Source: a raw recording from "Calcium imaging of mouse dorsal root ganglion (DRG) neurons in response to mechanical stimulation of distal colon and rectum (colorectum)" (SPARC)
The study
The authors stimulate the colorectum mechanically (distension, mucosal shear) and then chemically, recording which thoracolumbar and lumbosacral DRG neurons respond and where they lie.

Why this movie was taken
It is one of many recordings in the collection, not chosen for what it shows, and may be uneventful. It films a live ex vivo T12 ganglion (male, 18 weeks, zymosan group), widefield. VGLUT2 sensory neurons express GCaMP6f (brighter when calcium rises); only a small share of a ganglion's neurons serve the colon. The stimulus, read from the file name, is probably graded distension (15 to 60 mmHg); onset times are not recorded. Top panel: fluorescence as deposited, reduced in size. Bottom panel: same field, aligned, each spot's rise over its baseline relative to its surroundings (black none, white 4%), lightly smoothed in space and time. It hides changes shared by the whole field; focus shifts, movement or debris can light it up, and rings or crescents are probably dust. 175 frames, about 35 s (timed from this mouse's other recordings), one in 12 of 2100 kept, so brief events can be missed. Scale not recorded.

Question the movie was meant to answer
Do any neurons in this ganglion change their calcium signal during the probable distension, and if so which, when and where?

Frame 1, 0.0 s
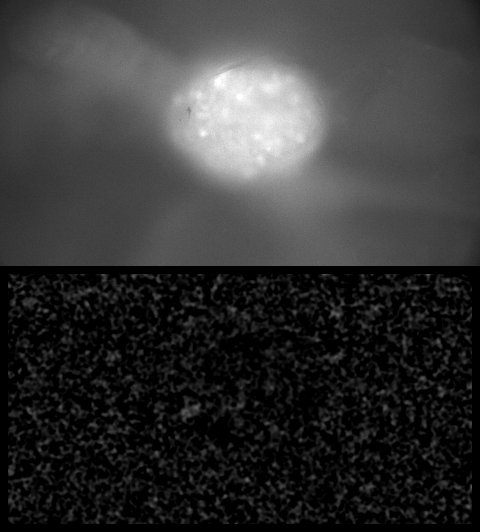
The ganglion holds the cell bodies of spinal sensory neurons, each sending one branch to peripheral tissue and another toward the spinal cord. The dim bands leaving the oval ganglion are probably its nerve and root. A few T12 neurons probably have endings in the attached colorectum. When the wall stretches, mechanically gated channels should depolarise those endings, and spikes travelling to the cell body open voltage-gated calcium channels there, so GCaMP6f brightens in that neuron alone. Graded distension therefore probes which neurons respond and at what pressure: in other work, some colonic afferents fire at low pressures and others only at noxious ones. Zymosan, an inflammatory agent, is used in mice to sensitise them.

At the start the ganglion looks close to rest. Scattered brighter cell bodies stand out from a diffuse glow, but this standing brightness reflects GCaMP6f level, depth and resting calcium together, so it does not identify active or colonic neurons. The change map is almost all fine noise, inside and outside the ganglion. One faint patch lies at the ganglion's edge near a bright cell; it could be slight ongoing activity or a small movement of that edge, and one frame cannot decide. No neuron is clearly responding yet.

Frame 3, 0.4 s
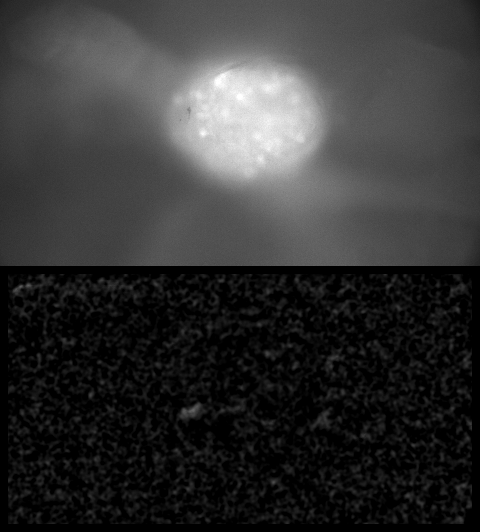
No neuron has clearly switched into a response. The cell bodies keep their pattern of brightness, so either distension has not begun or it has not yet driven enough spikes to load any visible soma with calcium.

The patch at the ganglion's edge beside the bright cell persists through 0.4 s and stands out more, partly because the surrounding noise has fallen, so it is more than single-frame flicker. A neuron there could be slightly raised in calcium from ongoing firing, which would be plausible after zymosan. But the patch is elongated, lies along the margin rather than filling a round soma, and has a darker area beside it. A fainter patch now appears at the opposite margin, and another lies well outside the ganglion. Together these favour a slight shift or focus change of the tissue, perhaps tugged by the attached preparation, over neuronal firing. A real calcium transient should fill one cell body, then decay over about a second or more.

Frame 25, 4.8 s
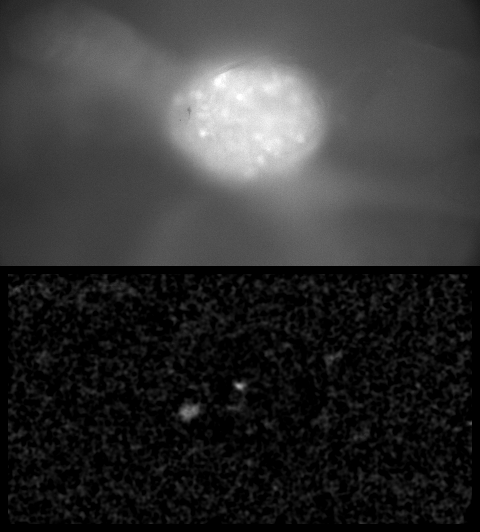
Two places in the ganglion now look like separate neurons gaining calcium, though the rises are small. The patch near the margin climbs from about 1.8 s, rounds up to a soma-like shape by 2.6 to 3.4 s and is still raised, perhaps slightly past its peak, at 4.8 s. That weakens my earlier preference for movement: a cell body loaded by repeated spikes should fill and stay bright like this, although its early elongated signal leaves some motion possible.

A second, smaller spot appears in the ganglion's interior at 3.4 s, strengthens by 4.0 s and persists. Its separate timing and position, while neighbouring cells stay flat, argue against a shared shift. Out-of-focus glow probably dilutes both rises.

If distension is ramping, the later cell may have a higher threshold, but without a pressure record ongoing firing explains them equally well. The faint signal around the opposite margin flickers and does not look like a soma.

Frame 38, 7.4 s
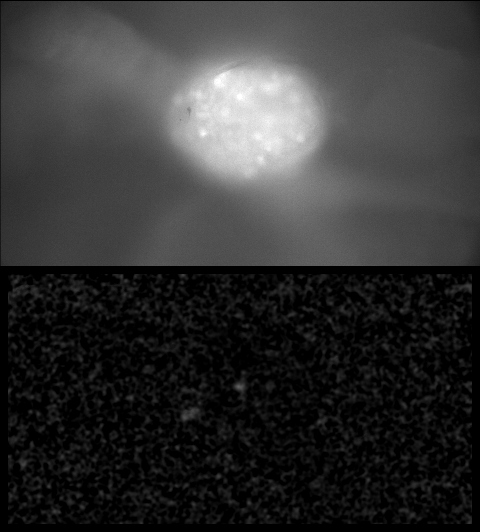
Both candidate neurons lose calcium signal, each on its own schedule, and the interior one then starts to rise again. The marginal cell stays clearly raised to about 6 s, then fades to less than half its peak by 7.4 s. This slow fall suits a soma whose firing has slowed, with pumps and exchangers probably clearing calcium faster than spikes bring it in, though an instant stop of firing would not be distinguishable here.

The interior cell fades sooner, from 4.8 s, is close to baseline at 6.6 s, and is back at 7.0 to 7.4 s. The ganglion makes its first small shift at 6.6 s, by under 1% of its length, and it shifts at the same moment in a second distension recording of this ganglion at another depth, so a first, mild pressure step is possible here. The interior cell's return could then be a stretch response or another irregular burst; the shift itself is too small to rule in or out.

Both cells had already risen once before the ganglion moved at all, which fits ongoing firing better than a pressure threshold. My suggestion of a higher threshold for the interior cell is therefore weaker, and no other neuron joins securely.

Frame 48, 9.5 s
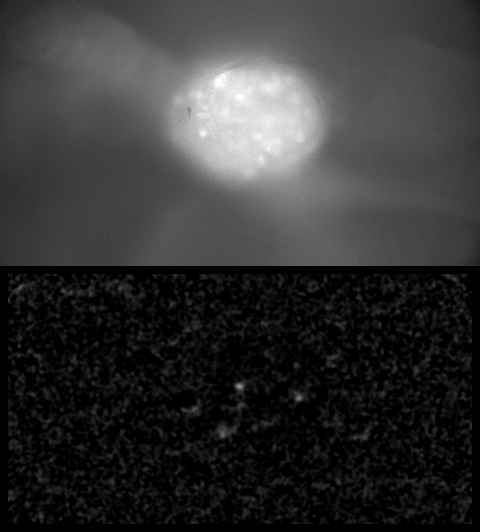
The interior neuron is taking up calcium again, more strongly than before. Its compact, soma-sized signal builds steadily from 7.4 s to about 8.9 to 9.1 s, then drops by 9.5 s while remaining visible. A second burst of spikes, entering faster than the soma can clear calcium, would do this. That makes a tissue shift a less likely reason for its return than I suggested at 7.4 s.

A broader, weaker rise begins nearer the lower margin at 7.8 s and persists, possibly a deeper soma blurred by overlying tissue. It turns crescent-like by 8.9 s, so motion could contribute. At 9.5 s a compact spot appears near the opposite margin, perhaps a third neuron starting to fire, but one frame cannot settle it, and faint streaks elsewhere hint at slight movement. The first marginal cell stays a weak, now elongated remnant.

These staggered onsets would suit recruitment during distension, but also independent ongoing firing.

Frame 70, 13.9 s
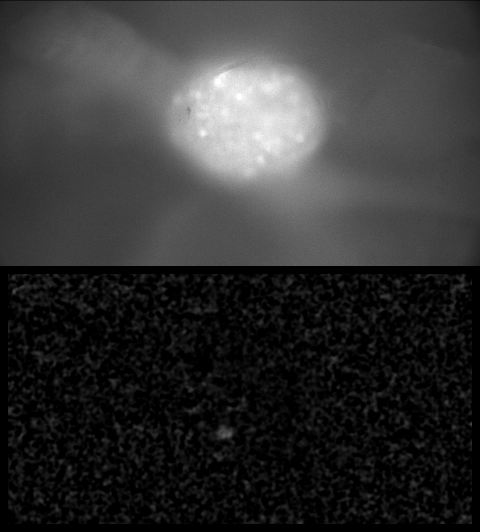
The third neuron proves real: it takes up calcium quickly and then clears it. Its compact, soma-sized signal, just emerging at 9.5 s, is strongest at 10.3 to 10.5 s, still high at 10.9 s, falling by 11.7 s and nearly lost at 12.5 s. A brief spike burst would produce this course, since GCaMP6f in DRG somata returns to baseline within about one to two seconds of a spike (PMC6513768), and tissue movement would hardly light one round cell alone. Meanwhile the interior neuron finishes its second transient by about 11 s.

The broader patch toward the lower margin is highest near 12.5 s and still raised, and more rounded, at 13.9 s, which suits a deeper neuron firing steadily, though a lasting focus change could also hold it up.

Similarly oriented crescents near the first marginal cell and the interior neuron strengthen together at 12.5 s and then weaken, so the marginal "remnant" I described is probably largely motion.

The third neuron's short response is probably ongoing firing. In a mucosal-flow recording of the same layer, a neuron at the same place fires twice in the first five seconds, before the flow visibly moves the tissue. A rapidly adapting response to pressure here is not excluded, but nothing requires it.

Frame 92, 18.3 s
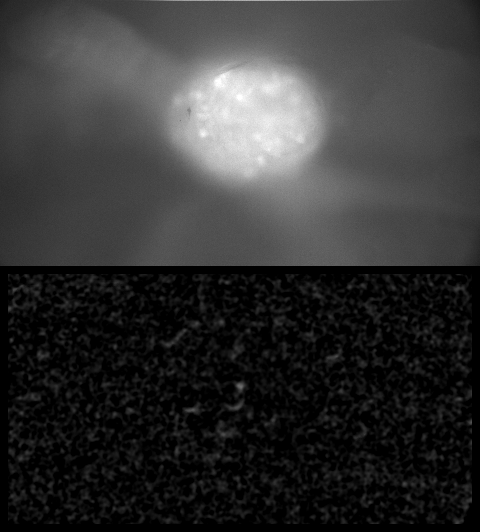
The interior neuron fires for the third time. Its compact spot is absent at 15.3 s, strong by 16.1 s, holds through 17.5 s and is weaker but present at 18.3 s, so calcium clearance may be starting to outpace entry. The spot has the same centre and soma size as in the rises that peaked near 4 and 9 s, so this is one neuron bursting repeatedly. It begins over a second after the ganglion makes a small shift, held from about 14 to 17 s, which could mark a mild pressure step. A delayed stretch response is therefore possible, but the cell's first burst came before any shift, and irregular ongoing firing explains all three.

The deeper neuron toward the lower margin loses signal gradually, to about half its 12.5 s level by 18.3 s. Its firing may be slowing, roughly ten seconds after onset.

A weak, broad rise appears higher in the interior at about 16 s and is clearest at 16.9 to 17.5 s. It could be another, deeper soma gaining a little calcium, though it is too faint to be sure.

Movement clouds the latest changes: by 18.3 s crescents return and streaks appear across the ganglion and along its margin. Activity remains sparse and staggered, without clear stepwise recruitment by pressure.

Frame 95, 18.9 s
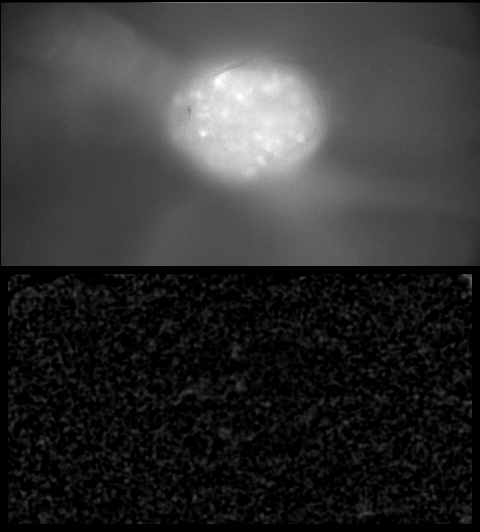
The ganglion is sliding from one side of its usual position to the other, so little of this interval can be read as calcium handling. The crescents and the streaks along the margin vanish together between 18.5 and 18.7 s. Separate neurons would not clear calcium in step, but tissue passing back through its starting position would lose all such marks at once. By 18.9 s the ganglion has begun to move beyond that position, and faint streaks appear on the other side of the same sites.

The interior neuron's spot falls by about two fifths between 18.3 and 18.7 s, but its place is still raised at 18.9 s, so the cell probably keeps some of its calcium load. Movement may exaggerate the fall, and the decline cannot be timed closely.

The deeper neuron toward the lower margin shows no sudden loss: it stays near half of its earlier peak, slightly lower at 18.9 s, as a slowly unloading soma would. The weak rise higher in the interior also lingers without becoming a clear soma.

No new neuron responds. A distension step or gut contraction tugging on the preparation could cause such movement, but movement alone cannot establish that.

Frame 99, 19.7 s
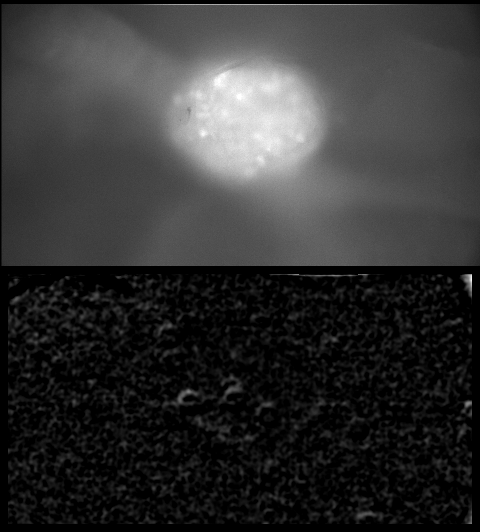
The ganglion keeps moving in one direction, and no neuron shows a convincing new calcium rise. Its shift grows steadily from 18.9 s to about 3% of its width at 19.7 s. Arcs sharpen together beside the marginal cell and in the interior, and similar arcs appear well outside the ganglion, where there are no sensory cell bodies to fire. Tissue sliding relative to fixed dust would produce this; several neurons activated in step would instead fill as rounded somata.

These arcs lie on the opposite side of each site from the crescents seen until 18.5 s. The earlier set therefore did not simply come back: the tissue crossed its starting position and went on. A steady one-way pull, as from a distending or contracting gut, fits this better than perfusion rocking the tissue.

The interior neuron's place is still raised and falling, but the arc overlaps it, so its clearance cannot be timed exactly. The deeper neuron toward the lower margin keeps a low, slowly falling signal among patches of motion, with nothing to suggest renewed firing.

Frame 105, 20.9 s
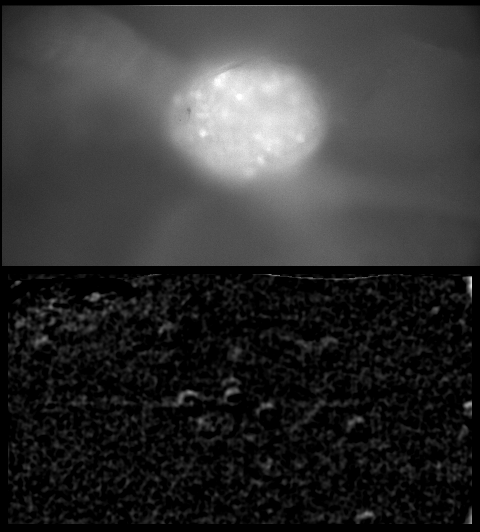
The ganglion is still being pulled further from its starting position, now by about 4% of its width, and no neuron shows a secure new calcium rise. The arcs beside the marginal cell and in the interior persist from 19.7 to 20.9 s, while another strengthens across the interior. Matching patches brighten beyond the ganglion and, from about 20.3 s, in the tissue around its probable nerve, where no sensory cell bodies are expected. Tissue sliding past fixed dust explains this better than firing. A slow contraction, drift or a distension step all remain possible.

The interior neuron is close to baseline by 20.9 s, so its third transient has run its course over about five seconds, longer than one spike would sustain and more like a burst.

Toward the lower margin, a small speck stands out by 20.5 s, but it lies beside the deeper neuron and appears with the motion marks. At that neuron's own position the signal keeps falling, so the cell is probably clearing its calcium.

A faint, broad rise returns in the upper interior at 20.7 to 20.9 s, at the same place as the weak rise of 16.9 to 17.5 s. That constancy suggests a deep soma, but with the tissue moving it is not proven.

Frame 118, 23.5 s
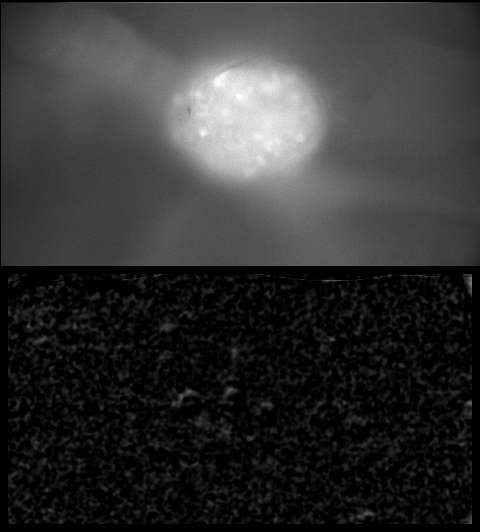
The ganglion is held displaced, by about 5% of its width, then released abruptly between 23.3 and 23.5 s. The arcs barely change from 20.9 to 23.1 s, then weaken together by 23.5 s, both in the ganglion and around its probable nerve, a synchrony that separate neurons clearing calcium would hardly produce. The whole hold lasts about four and a half seconds, and the same ganglion is displaced and released at nearly the same times in the repeat distension recording. That points to the stimulus: in this group's earlier work distension came in 5-second steps (PMC6513768). A spontaneous gut contraction or drift is now less likely.

No soma fills clearly and newly during the hold. A faint, broad rise in the upper interior is highest near 21.7 s and declines from about 22.5 s, before the release, so displacement explains it poorly and a deep, weakly active neuron is possible.

The deeper neuron toward the lower margin drops to baseline by about 21.3 s and shows faintly again from 23.3 s as the tissue returns. It may be firing again, or the displacement may have hidden a rise that never ended. The interior neuron has probably cleared most of its calcium.

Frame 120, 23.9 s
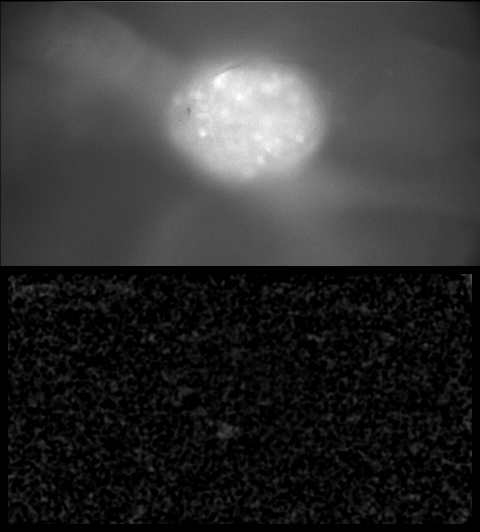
The ganglion finishes settling back, and what survives is more likely to be calcium in a cell body. The arcs weaken by 23.7 s and are essentially gone by 23.9 s, along with most of the patches around the probable nerve.

The deeper neuron toward the lower margin stands out as the exception: its signal gathers into a rounder patch and brightens modestly at 23.7 and 23.9 s while the motion signals disappear. A soma gaining calcium from renewed firing, or still holding some, would explain this. The rise is small so far, and the last of the settling could still contribute.

The faint upper-interior signal fades too, but gradually and still above its surroundings at 23.9 s, whereas the arcs dropped at once. A deep neuron slowly clearing a small calcium load fits that better than displacement, although the signal is close to the noise. The interior neuron's remnant is lost in the noise, which suits calcium near its baseline. No new neuron is recruited.

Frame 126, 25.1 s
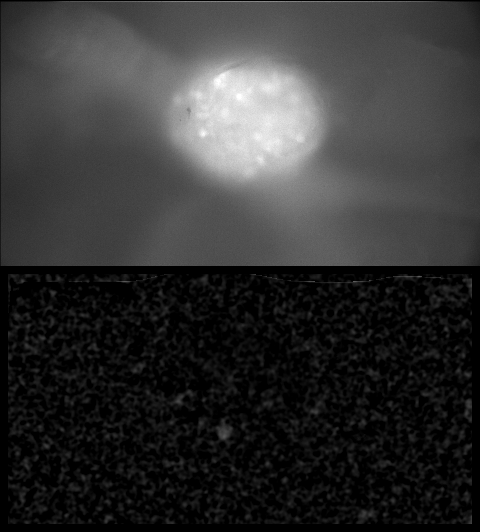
The deeper neuron toward the lower margin is gaining calcium again. Its weak patch becomes a compact, soma-sized spot by 24.1 to 24.3 s, strengthens modestly to about 24.5 to 24.9 s and is still present, perhaps slightly weaker, at 25.1 s. The spot has the same centre and size as this neuron's long rise of 8 to 20 s, so it is very probably the same cell. Because it strengthens while the arcs are absent and neighbouring somata stay flat, displacement explains it poorly. Renewed or faster firing, letting calcium in through voltage-gated channels faster than the cell clears it, would fit better.

The timing is informative: the cell keeps filling after the ganglion has been released, so this is not a simple response to a held stretch. Ongoing firing, or an after-effect of the previous pull, could each produce it.

The ganglion may be starting to shift again at 25.1 s: a faint streak returns near the marginal cell and another patch appears well outside the ganglion. No other neuron responds, so this looks like one cell's activity rather than pressure-driven recruitment of several afferents.

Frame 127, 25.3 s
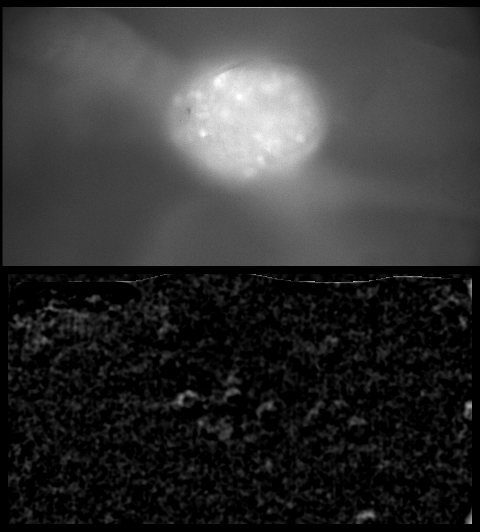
The ganglion is pulled abruptly out of position, by about 6% of its width, and no neuron shows a secure new calcium rise. Within 0.2 s, arcs with the same orientation return beside the marginal cell and at two interior sites, while patches appear around the probable nerve and well beyond the ganglion. The image border jumps while the ganglion stays nearly in place, so the file was probably already motion-corrected and the tissue really moved. Fixed dust, carried across the tissue by that correction, would leave such arcs.

Smooth-muscle contraction usually develops over seconds, so this speed favours an imposed tug. The ganglion jumps within about 0.2 s of this moment in the repeat distension recording too, and not in the mucosal-flow recordings, so a pressure step is the likely cause, although no pressure is recorded.

The deeper neuron toward the lower margin is still raised at its own position but no longer brightening, and new specks beside it make its signal look broader and patchier. The pull has not visibly driven this cell to fire more.

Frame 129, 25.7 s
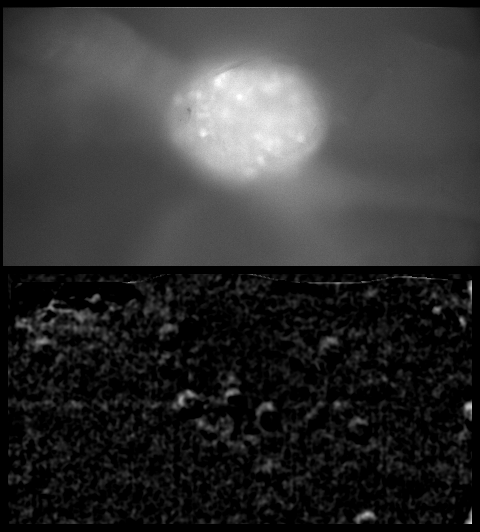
The ganglion is held in its displaced position, and no neuron shows a secure new calcium rise. The arcs beside the marginal cell and in the interior persist and strengthen from 25.3 to 25.7 s, with deeper dark areas on the same side. Patches strengthen alongside them around the probable nerve and just beyond the opposite margin, where firing somata are not expected. After the abrupt jump the tissue has not sprung back, which suits a held pull such as a distension step better than a brief bath disturbance, though 0.4 s is short and smoothing in time could exaggerate the growth.

The deeper neuron toward the lower margin is still raised but slowly fading at its own position. The specks that make a broken outline next to it belong with the motion marks, and should not be read as that soma changing shape or as a neighbour firing. A stretch strong enough to move the whole ganglion therefore produces, so far, no visible spike burst in any soma.

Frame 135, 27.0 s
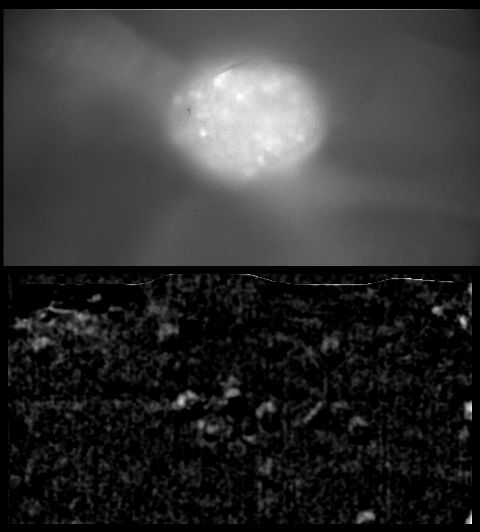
The ganglion stays displaced for more than another second and is drawn slightly further, and no neuron shows a calcium rise that can be separated from this movement. The arcs in the interior and the patches around the probable nerve persist from 25.7 to 27.0 s. A hold this long further favours a sustained pull, such as a distension step, over a brief bath disturbance.

The arc beside the marginal cell fills into a compact spot from about 26.4 s, and another small spot sharpens near the lower margin. Stretch-driven spikes loading two somata could look like this, but these spots are better explained by fixed dust. They grow as the displacement grows, and they appear at nearly the same places in the camera's view in the repeat recording, where the ganglion itself sits elsewhere in the frame. Real somata would have moved with the tissue.

The deeper neuron toward the lower margin, beside the second spot, goes on losing calcium signal at its own position, and is now at about half its level of 24.5 s.

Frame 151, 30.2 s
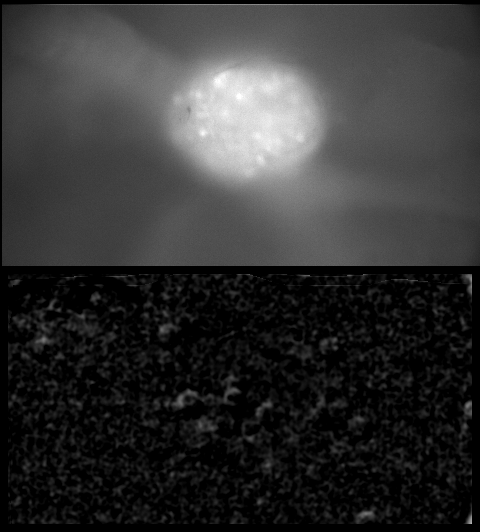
The ganglion is held displaced until about 30.0 s, then moves most of the way back by 30.2 s, and no neuron shows a secure calcium rise. The spots beside the marginal cell and near the lower margin stay almost constant from 28 s to the release, without the build-up or decay expected of a spike burst. They then fade together with the interior arcs and the patches around the probable nerve, as fixed dust would.

The deeper neuron toward the lower margin reaches baseline at its own position by about 28.5 s, so its last transient began in the pause between pulls and ended during this one. What remains near it at 30.2 s lies to one side and belongs to the movement.

This second hold lasts nearly five seconds and pulls the ganglion about two thirds further than the first. A longer reach on a second equal-length hold is what rising pressure steps should do, and 5-second steps from 15 to 60 mmHg are the protocol in earlier work from this preparation (PMC6513768). These are therefore probably the two strongest steps, with repeated gut contraction a weaker alternative. On that reading, even the strongest stretch recruits no clearly visible neuron here, although the motion could hide small responses.

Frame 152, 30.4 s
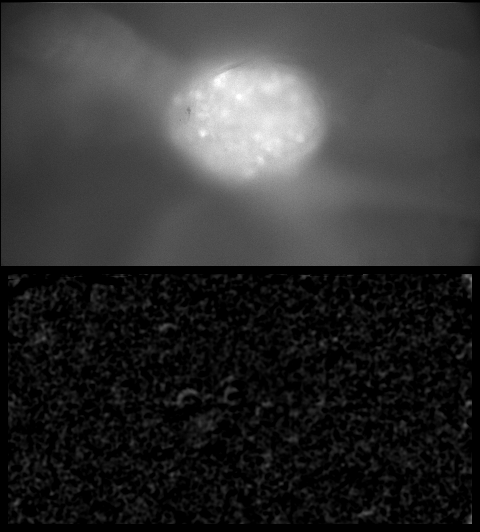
The ganglion finishes most of its return from the second hold, and no neuron shows a new calcium rise. Within 0.2 s the patches around the probable nerve fade and the arc deeper in the interior nearly disappears, while the image border moves further back. This shared, rapid loss suits tissue relaxing after a pull, rather than separate neurons clearing calcium.

The signal beside the marginal cell thins to a hollow half-ring, matching another just outside the ganglion, where no cell body is expected to fire. That further supports fixed dust seen against slightly displaced tissue, and gives no sign that this neuron still holds raised calcium.

The haze toward the lower margin lies beside the deeper neuron rather than on it, and dims along with the motion signals, so displacement probably supplies it. The neuron's own position is already at baseline.

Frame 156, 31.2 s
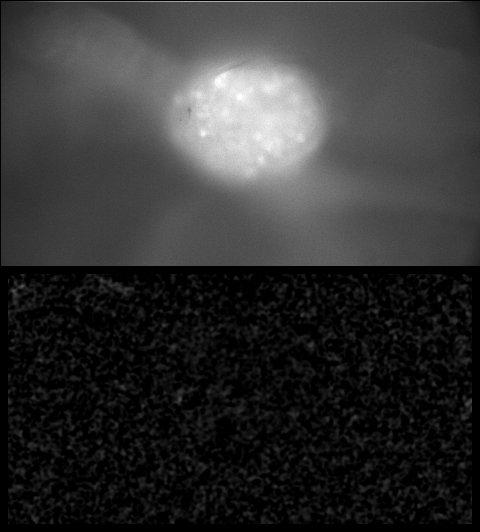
The ganglion is back near its earlier position, and its neurons look close to their calcium baseline. The hollow arcs beside the marginal cell and in the interior thin out by 30.8 s and are essentially gone by 31.2 s, leaving only a faint fleck beside the marginal cell that does not fill a soma.

The haze near the lower margin lasts slightly longer, still visible at 30.8 s and lost in the noise by 31.2 s. It lies to one side of the deeper neuron, whose own position stays dark throughout, so the final settling of the tissue explains it better than a soma clearing its last calcium.

With motion largely gone, no soma emerges still bright, so the second hold left no lasting calcium load in any visible neuron. Brief or small responses during it could still have been masked. A faint streak appears along the edge of the probable nerve at 31.2 s; with no cell bodies expected there, slight movement is likelier than firing.

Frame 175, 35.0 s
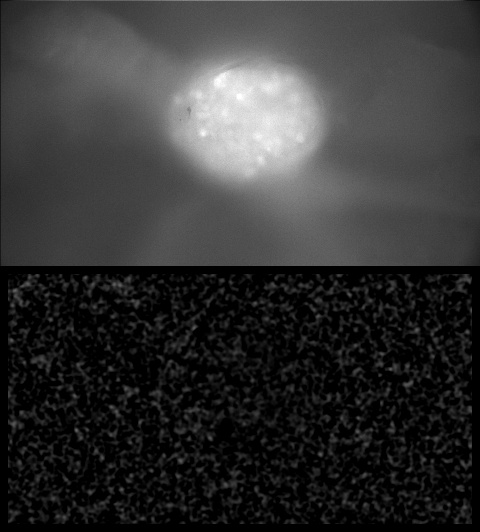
The ganglion stays almost still and most of its neurons sit near their calcium baseline, with one probable weak exception. A faint, soma-sized patch in the upper interior starts to rise at about 32 s, is highest near 33 s, stays in place through 34.4 s and is not distinguishable by eye at 35.0 s. A low firing rate in one neuron, perhaps a deep one, could raise calcium this slightly. It sits where the faint rises of about 17 and 21.7 s appeared, it returns without arcs, and it was absent during the largest displacement, so movement explains it poorly. It begins about two seconds after the last pull has ended, which is late for a direct stretch response. The final frame is noisier, probably because smoothing has fewer neighbouring frames there, so the patch's loss need not mean calcium clearance.

The deeper neuron toward the lower margin does not fire visibly again. Across the recording, a few neurons show small, staggered, mostly transient calcium rises, some before the ganglion first shifts and none that repeats with each pull. Ongoing firing explains them better than distension, although motion during the two holds could have hidden other responses.

